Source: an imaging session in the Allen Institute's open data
# Inhibitory cells in visual cortex tell apart two gratings of the same orientation, and quieten when the mouse drinks

Inhibitory neurons in mouse visual cortex are usually described as generalists. They are thought to sum the activity of many neighbours and to care little about the details of an image. In this mouse, on the first stage of training, their average fitted that description: it rose when she ran and told rather little about the screen.

The individual cells did not fit it. More than four in ten distinguished two gratings of the same horizontal orientation, which apparently differed only in where the light and dark bars lay. They held the distinction for as long as the picture stayed up. Half preferred one grating and half the other, so the difference vanished from the average. For the matching pair of vertical gratings, almost no cell kept a consistent preference. A second surprise followed each rewarded change of picture: after a brief burst, two thirds of the cells fell below their earlier level as the mouse drank.

## The circuit and the experiment

Cortical inhibition comes from several families of cells. Parvalbumin (PV) cells mainly inhibit the cell bodies of excitatory neurons, and somatostatin (SST) cells their dendrites. VIP cells mainly inhibit other inhibitory cells. Layer 1, just under the surface, has its own inhibitory cells among the long-range fibres that end there. In this 107-day-old female, the calcium indicator jGCaMP8s was targeted to all inhibitory neurons, so the families were recorded together and cannot be told apart.

The sample is 555 cells in a patch of primary visual cortex 400 µm wide. They lay at eight depths from 40 to 320 µm, roughly from layer 1 to the bottom of layer 2/3, and were imaged 9.5 times a second. Activity is given as fluorescence above baseline (% ΔF/F), and differences in it as percentage points.

The session was the 15-minute introduction to a change-detection task (Garrett et al., 2020, eLife). A stationary grating filled the screen and switched between horizontal and vertical 118 times, typically every 7 seconds. A free drop of water followed each switch by 0.11 s. The mouse was head-fixed on a running disc. She ignored the first drop, then licked within a second of every later change, typically after 0.45 s. Because water always came, this does not show that she was using the picture.

Each orientation came in two versions, half a turn apart, called A and B here. Turning a grating by half a turn keeps its orientation but can swap its light and dark bars. I take A and B to differ in this way, in what is called spatial phase. Both that reading and the names horizontal and vertical rest on the logged angles and the usual display convention, since the images themselves were not available.

## 1. Many inhibitory cells distinguish two horizontal gratings

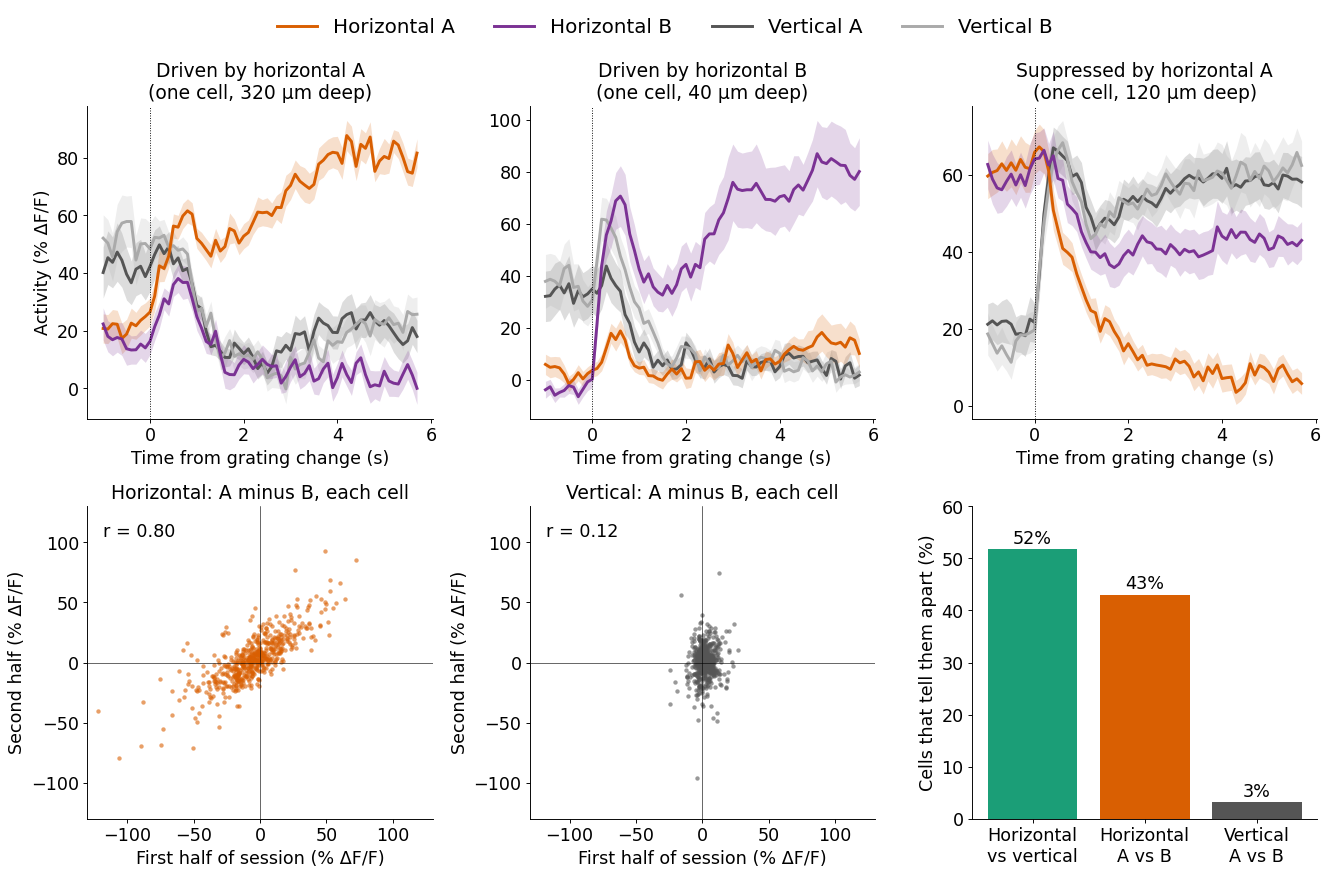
Between 3 and 5.7 s after a change, when the drink was normally over, 239 cells (43%) responded differently to horizontal A and B, allowing for running, licking and time in the session. That is nearly as many as distinguished horizontal from vertical (52%). The figure shows three especially clear cells; shading in all figures is the standard error. The typical selective cell sat at 43% ΔF/F under its preferred grating and 20% under the other.

The two camps were almost exactly balanced, with 121 cells preferring A and 118 preferring B. Mean activity under the two gratings differed by less than one point. Yet the pattern across cells identified the grating on all 58 horizontal presentations when these were held out for testing, and the cells at any single depth were 91–100% correct. Selective cells made up 30–65% of each plane, including 48% at 40 µm. Preferences in the first half of the session predicted those in the second (correlation 0.80).

The mouse's running and licking did not reveal which grating was up. Nor did the cells borrow the signal from the surrounding mesh of fibres, the neuropil, where the difference was about one seventh as large. The camps were intermingled: selective cells within 50 µm of each other sideways shared a preference 50% of the time across all depths, and 58% within a plane, neither clearly above chance.

Earlier recordings in anaesthetised mice found that PV and VIP cells mostly have overlapping regions for light and dark and are only weakly modulated as bars drift past (Mesik et al., 2015, Frontiers in Neural Circuits). Such cells should care little about bar position. The results need not conflict. The bars in the published protocol are wide, 12.5 degrees each, so one bar can cover much of a cell's receptive field. A cell whose inputs lean slightly towards light or dark, or towards one edge, would then get a steady bias that several seconds of calcium build-up would make plain. That mechanism is a guess. What the session shows is that one picture recruits a different set of inhibitory cells from the other, at the same total activity.

## 2. The same cells barely distinguish two vertical gratings

Only about 3% of cells separated vertical A from B over the session. The population identified these gratings 76% of the time, above chance but far from perfectly. Preferences in the two halves of the session were almost unrelated (correlation 0.12).

Weak drive from vertical bars is unlikely to be the whole reason. Of the 65 cells that were more active under vertical than horizontal gratings, none separated the vertical pair, while 27 separated the horizontal pair.

The vertical signal also changed with time. In the first half of the session no cell carried it, and identification was at chance (48%). In the second half roughly 30–60 cells did, depending on how movement is allowed for, and identification reached 79%.

My best guess is that the cause lies in the eyes. Head-fixed mice move their eyes mainly sideways, in jumps of about 10–20 degrees (Meyer et al., 2020, Current Biology). A sideways jump slides the eye along horizontal bars and leaves their image unchanged. The same jump can replace a light vertical bar with a dark one. Cells faithful to the retinal image would then look reliable for horizontal gratings and unreliable for vertical ones, except when gaze settled.

Eye position was not available to test this, and one observation counts against it. A wandering gaze should make responses to vertical gratings more variable from trial to trial, and they were slightly less variable than responses to horizontal ones. The receptive fields may instead have sat where the two vertical gratings looked much alike. Either way, the late arrival of the vertical signal is not good evidence of learning.

## 3. The stripe signal outlasts the onset, and running enlarges it

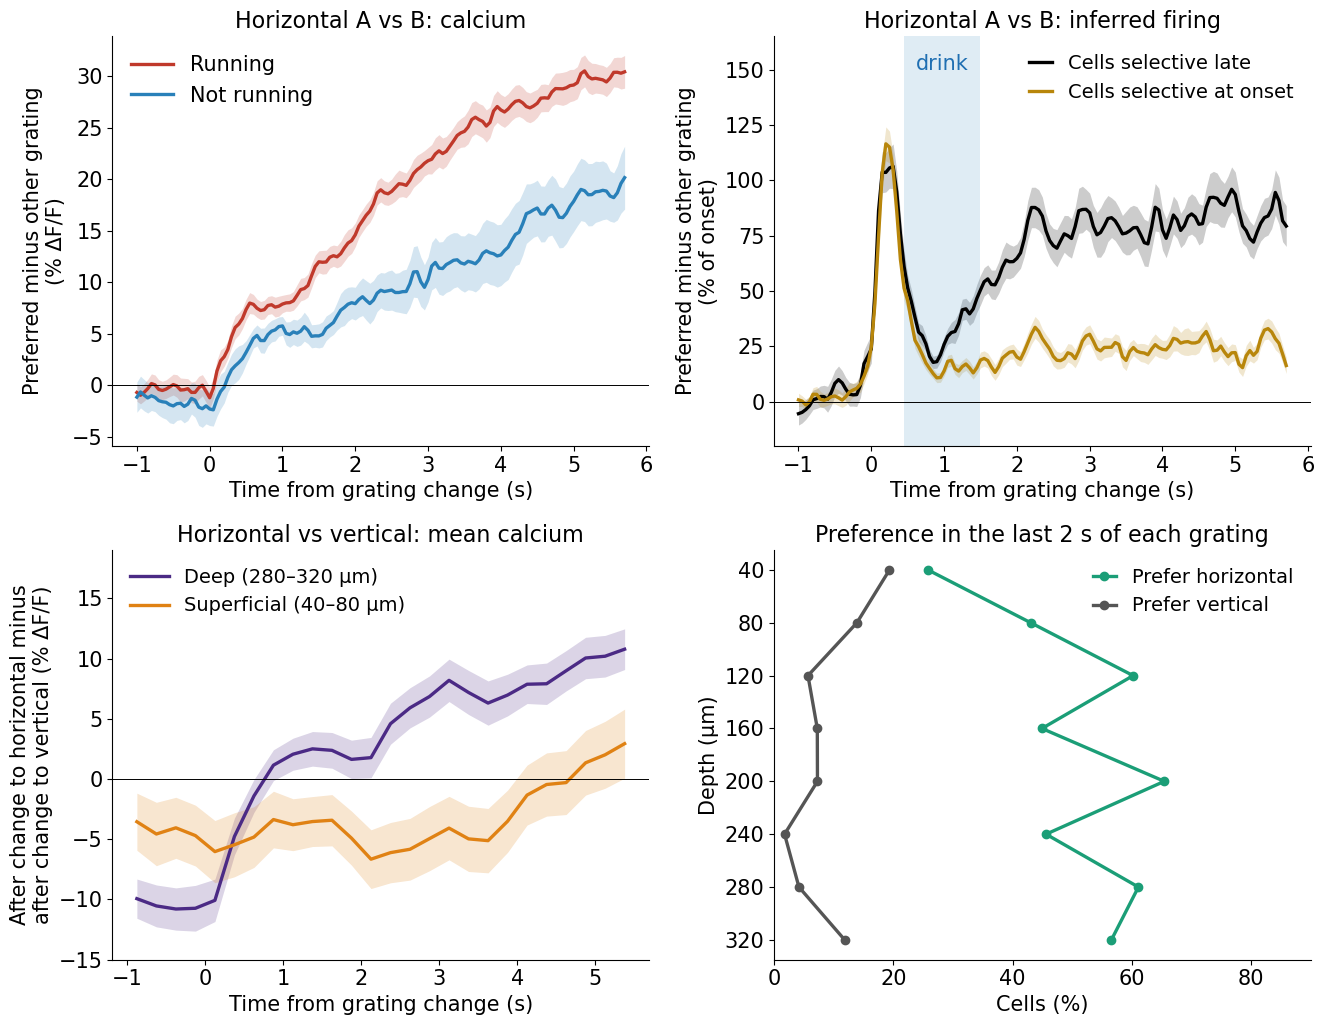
The population identified the horizontal grating on 96% of presentations within about a quarter of a second. The calcium difference between preferred and other grating then kept growing, from 7 points at 0.5–1 s to 26 points after 5 s. It grew on nearly every presentation.

Much of this ramp may be calcium accumulating. If calcium takes about two seconds to clear, the underlying firing had three stages. The difference between gratings appeared in a burst, fell to 31% of that size while the mouse drank, and returned to a plateau at 85%. If it clears in half a second, the same traces mean that the difference in firing barely dipped and then doubled. A smaller, overlapping group of 56 cells, picked for being selective at the onset, adapted far more. With slow clearance, their burst was three times as large, and they settled at 24% of it. Both fading and growing responses have been described among inhibitory cells in this area (Heintz et al., 2022, Nature Communications). Here the slow rise may equally reflect the end of the drink.

After a horizontal grating was replaced, its calcium trace halved in 1.2 s and still identified the vanished grating 82% of the time five seconds later. This looks like a memory, but lingering calcium is the simpler explanation. Imaging alone cannot separate it from slowly fading firing.

The sustained difference was 1.6 times as large when the mouse ran as when she did not (27 against 17 points), although the grating could be identified without error in both states. Running therefore scaled the selective signal as well as raising overall activity. That would follow if these cells inherit their selectivity from excitatory neurons, whose visual responses are known to grow during locomotion. The signal weakened by only about a tenth over the 15 minutes.

## 4. A preference for horizontal is stronger and faster in deeper cells

At 3–5.7 s after a change, 223 cells preferred horizontal gratings and 65 preferred vertical. At 280 and 320 µm the counts were 78 and 14, out of 142 cells, and horizontal gratings raised mean activity by 9 points relative to vertical ones. At 40 and 80 µm the counts were nearly even, 33 and 28 out of 139. The neuropil favoured horizontal at every depth, but the contrast between deep and superficial cells survived its complete subtraction.

The balance near the surface was temporary. Because the orientations alternated, each grating began with calcium left by the other. Deep cells swung in favour of horizontal within a second, and superficial cells only after nearly five (lower panels above). In the last two seconds of each grating, 35% of superficial cells preferred horizontal and 16% vertical, against 59% and 8% of deep cells. Firing inferred from the calcium showed the superficial bias too.

The superficial cells were well informed about orientation, which they identified on 94–97% of presentations, but their preferences were more evenly divided. A plausible reading is that deeper inhibitory cells pool a horizontal bias from the ascending visual pathway, while cells in and near layer 1 receive it less directly, among other inputs. The changing mix of cell families with depth could contribute. So could the eyes, if horizontal edges stay on the same receptive fields for longer.

## 5. Movement lifts nearly every cell at every depth

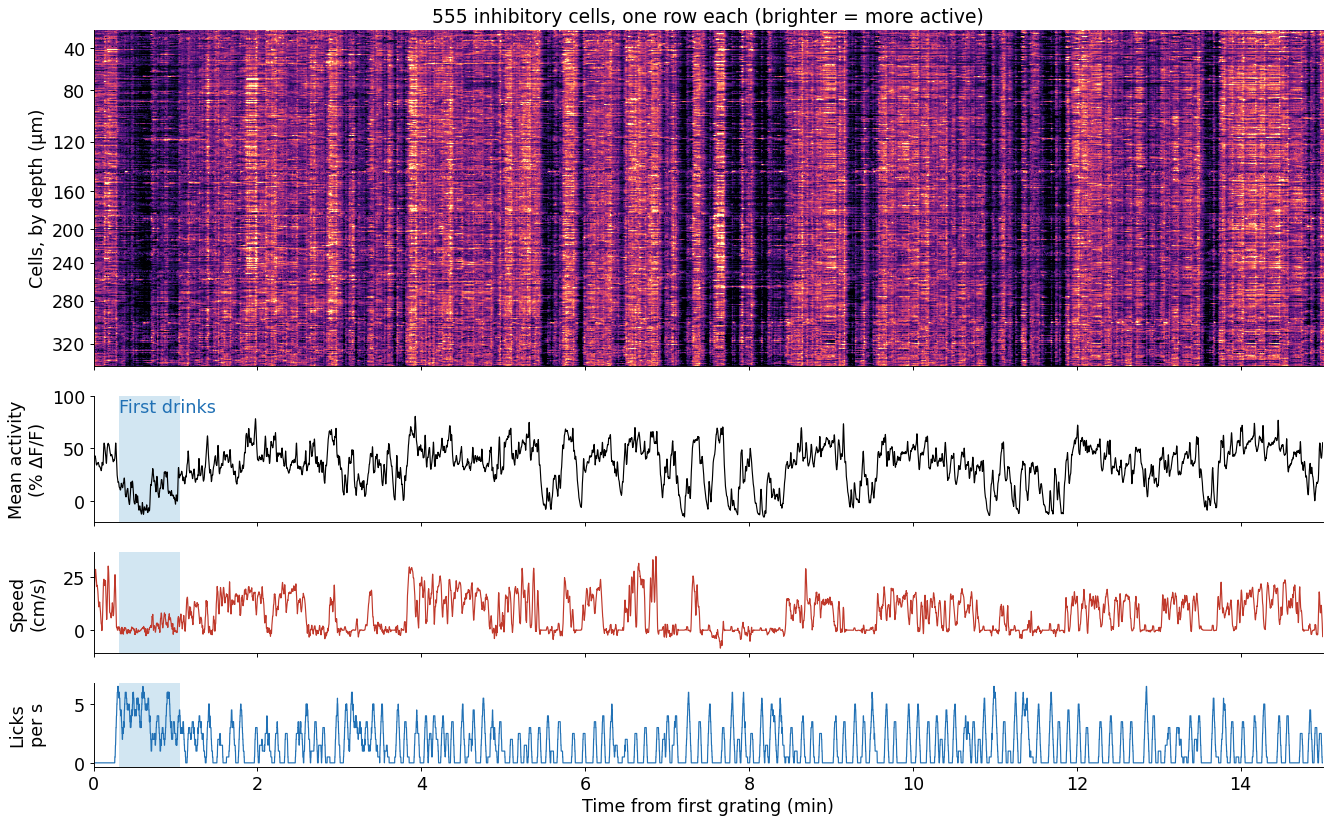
The largest signal in the circuit was shared by almost all its cells, and forms the vertical bands in the figure. This one fluctuation accounted for 38% of the variance in their activity, averaged over half a second. The mouse ran about half the time, and 520 cells (94%) were significantly more active then than when she was still. Only two were less active. The excited fraction was 89–98% at every depth.

Mean activity was 9% ΔF/F in stillness, 27% when she shuffled the disc without advancing, and 45% when she ran. Speed itself added less: 40% at 5–10 cm/s and 52% above 20 cm/s. Individual cells gained different amounts, from 13 to 62 points across the middle four fifths, and each tended to keep its own amount through the session (correlation 0.79). In held-out stretches, disc movement predicted 58% of the variance in mean activity. The gratings and their timing alone predicted no more than 7%.

Movement of the brain is an unlikely cause, because it should brighten some cells and dim others. The steep step between stillness and shuffling suggests arousal more than a speed signal, although without pupil measurements the two cannot be separated.

Distance mattered little. Cells within 50 µm of each other in a plane had a correlation of 0.38, and cells more than 300 µm apart 0.34. Cells separated by at least 240 µm in depth still reached 0.28. Beneath the shared signal and the effects of stimulus and behaviour lay a weak local coupling, 0.08 for the nearest neighbours and about half that at 50–100 µm. Shared neuropil may supply some of it.

Running is known to excite PV, SST and VIP cells together during visual stimulation, whereas SST cells respond much less in darkness (Pakan et al., 2016, eLife). A high-contrast grating that never leaves the screen may explain the near unanimity here. In the brief period before the first grating, running brought mean activity to only 19%, although a two-second run just after the last one reached 46%. Some subtypes fire most at rest (Bugeon et al., 2022, Nature), and such cells were almost absent from this sample.

## 6. Each change triggers a burst that hardly habituates

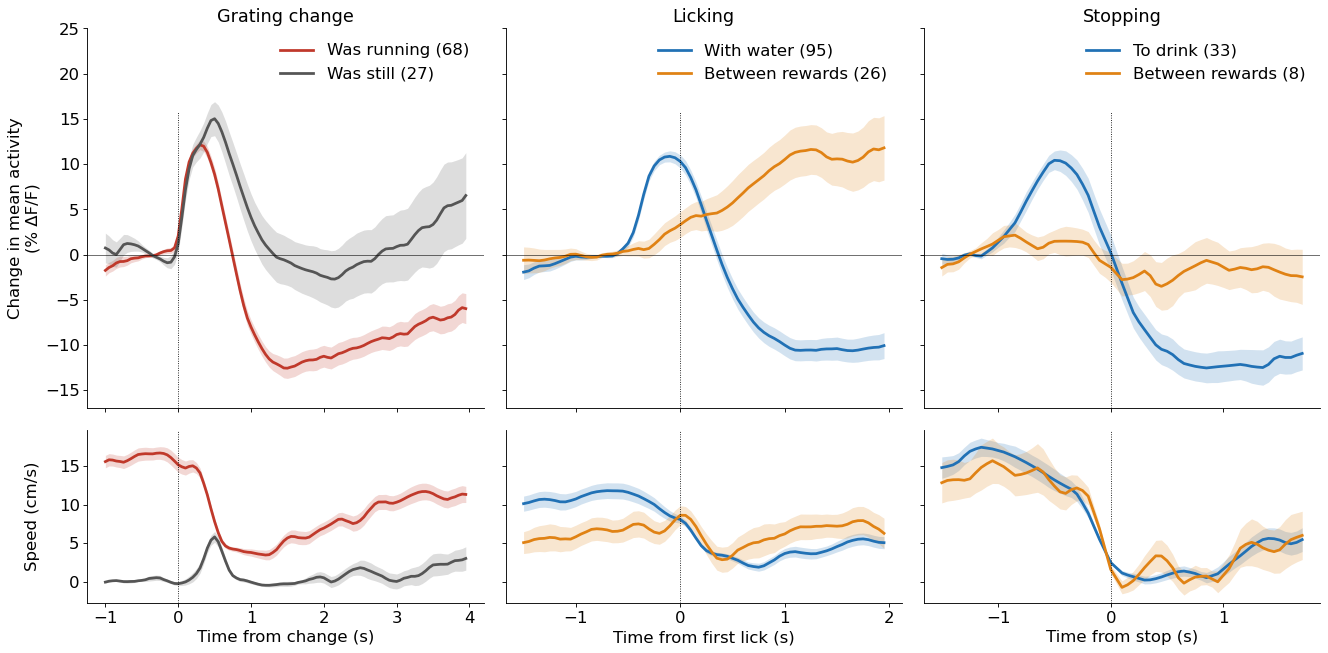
A change of grating, with its drop of water, excited 432 cells (78%) and suppressed 19. The typical excited cell reached half its peak in about 0.1 s, well before the first lick. Mean activity rose by 11 points over the first half second. The typical cell's burst was about twice as large at 280–320 µm as at 80–160 µm.

Unlike the sustained stripe signal, the burst was indifferent to running: 11 points when the mouse had been running and 12 when she had been still, on top of very different baselines. It also hardly changed with repetition, at 11.5 points in the first quarter of the session and 10.3 in the last, with no significant trend. Between the same quarters, her licking in the two seconds before a change fell from 1.0 to about 0.5 licks per second.

Cells differed reproducibly in timing, with peaks clustering near 0.2 and 0.45 s. The early peak is probably direct visual drive. The later one coincides with the first lick and, in a resting mouse, a jerk of the disc. It could come from that movement, from the local network, from slower calcium handling, or from the reward, which is known to excite VIP cells across the cortex early in learning (Szadai et al., 2022, eLife). Picture and water always came together, so this session cannot choose among these.

## 7. Inhibitory activity falls during drinking

Within a second of the change, the burst gave way to a trough. At 1.3–2.3 s, 372 cells (67%) were below their level before the change, and the mean was down by 9 points. Only 41 cells were above it, and 13 of those lay in the shallowest plane.

The mouse usually slowed to drink, but slowing alone did not reproduce the trough. When she stopped running for water, activity fell by 12 points. When she stopped as abruptly between rewards, it changed little, although there were only eight such stops. Brief licking did not reproduce it either. Rewarded bouts were followed by a fall of 10 points, whereas 26 bouts between rewards were followed by a rise of 11. Those bouts had half as many licks and began from lower activity; allowing for this and for speed shrinks the gap to about 7 points. Among rewarded trials with similar starting activity and speed, more licks went with a deeper trough.

The most striking case, a single episode, came when she first found the water. For 45 seconds she licked at nearly four licks per second, and mean activity dropped from 41% to 8% ΔF/F. This matched her average in stillness, although she was still shifting the disc. Her movement and the gratings predicted 29%.

There are limits to this reading. When she was already still and activity already low, drinking brought no clear further fall (2 ± 3 points). Every drink also followed a change of picture, so the trough could partly be an after-effect of the visual burst. It was deeper after changes to vertical than to horizontal (14 against 5 points), as the cells' horizontal bias predicts. My guess is that drinking briefly withdraws the arousal-related drive that movement supplies, and has little to withdraw from a resting animal. Licking in search of water would keep that drive on.

## What this circuit appears to do

In this one mouse, the amount of inhibitory activity and its distribution among cells carried largely different information. The amount mainly followed what she was doing: high when she moved, briefly higher at each change, and low when she rested or drank. The distribution followed the image, apparently down to the position of its bars, and did so from the start of training. Excitatory cells were not recorded, so the effect on them is unknown. If the two camps of inhibitory cells contact different targets, inhibition could shape the cortical image of a stationary scene in finer detail than its average suggests.

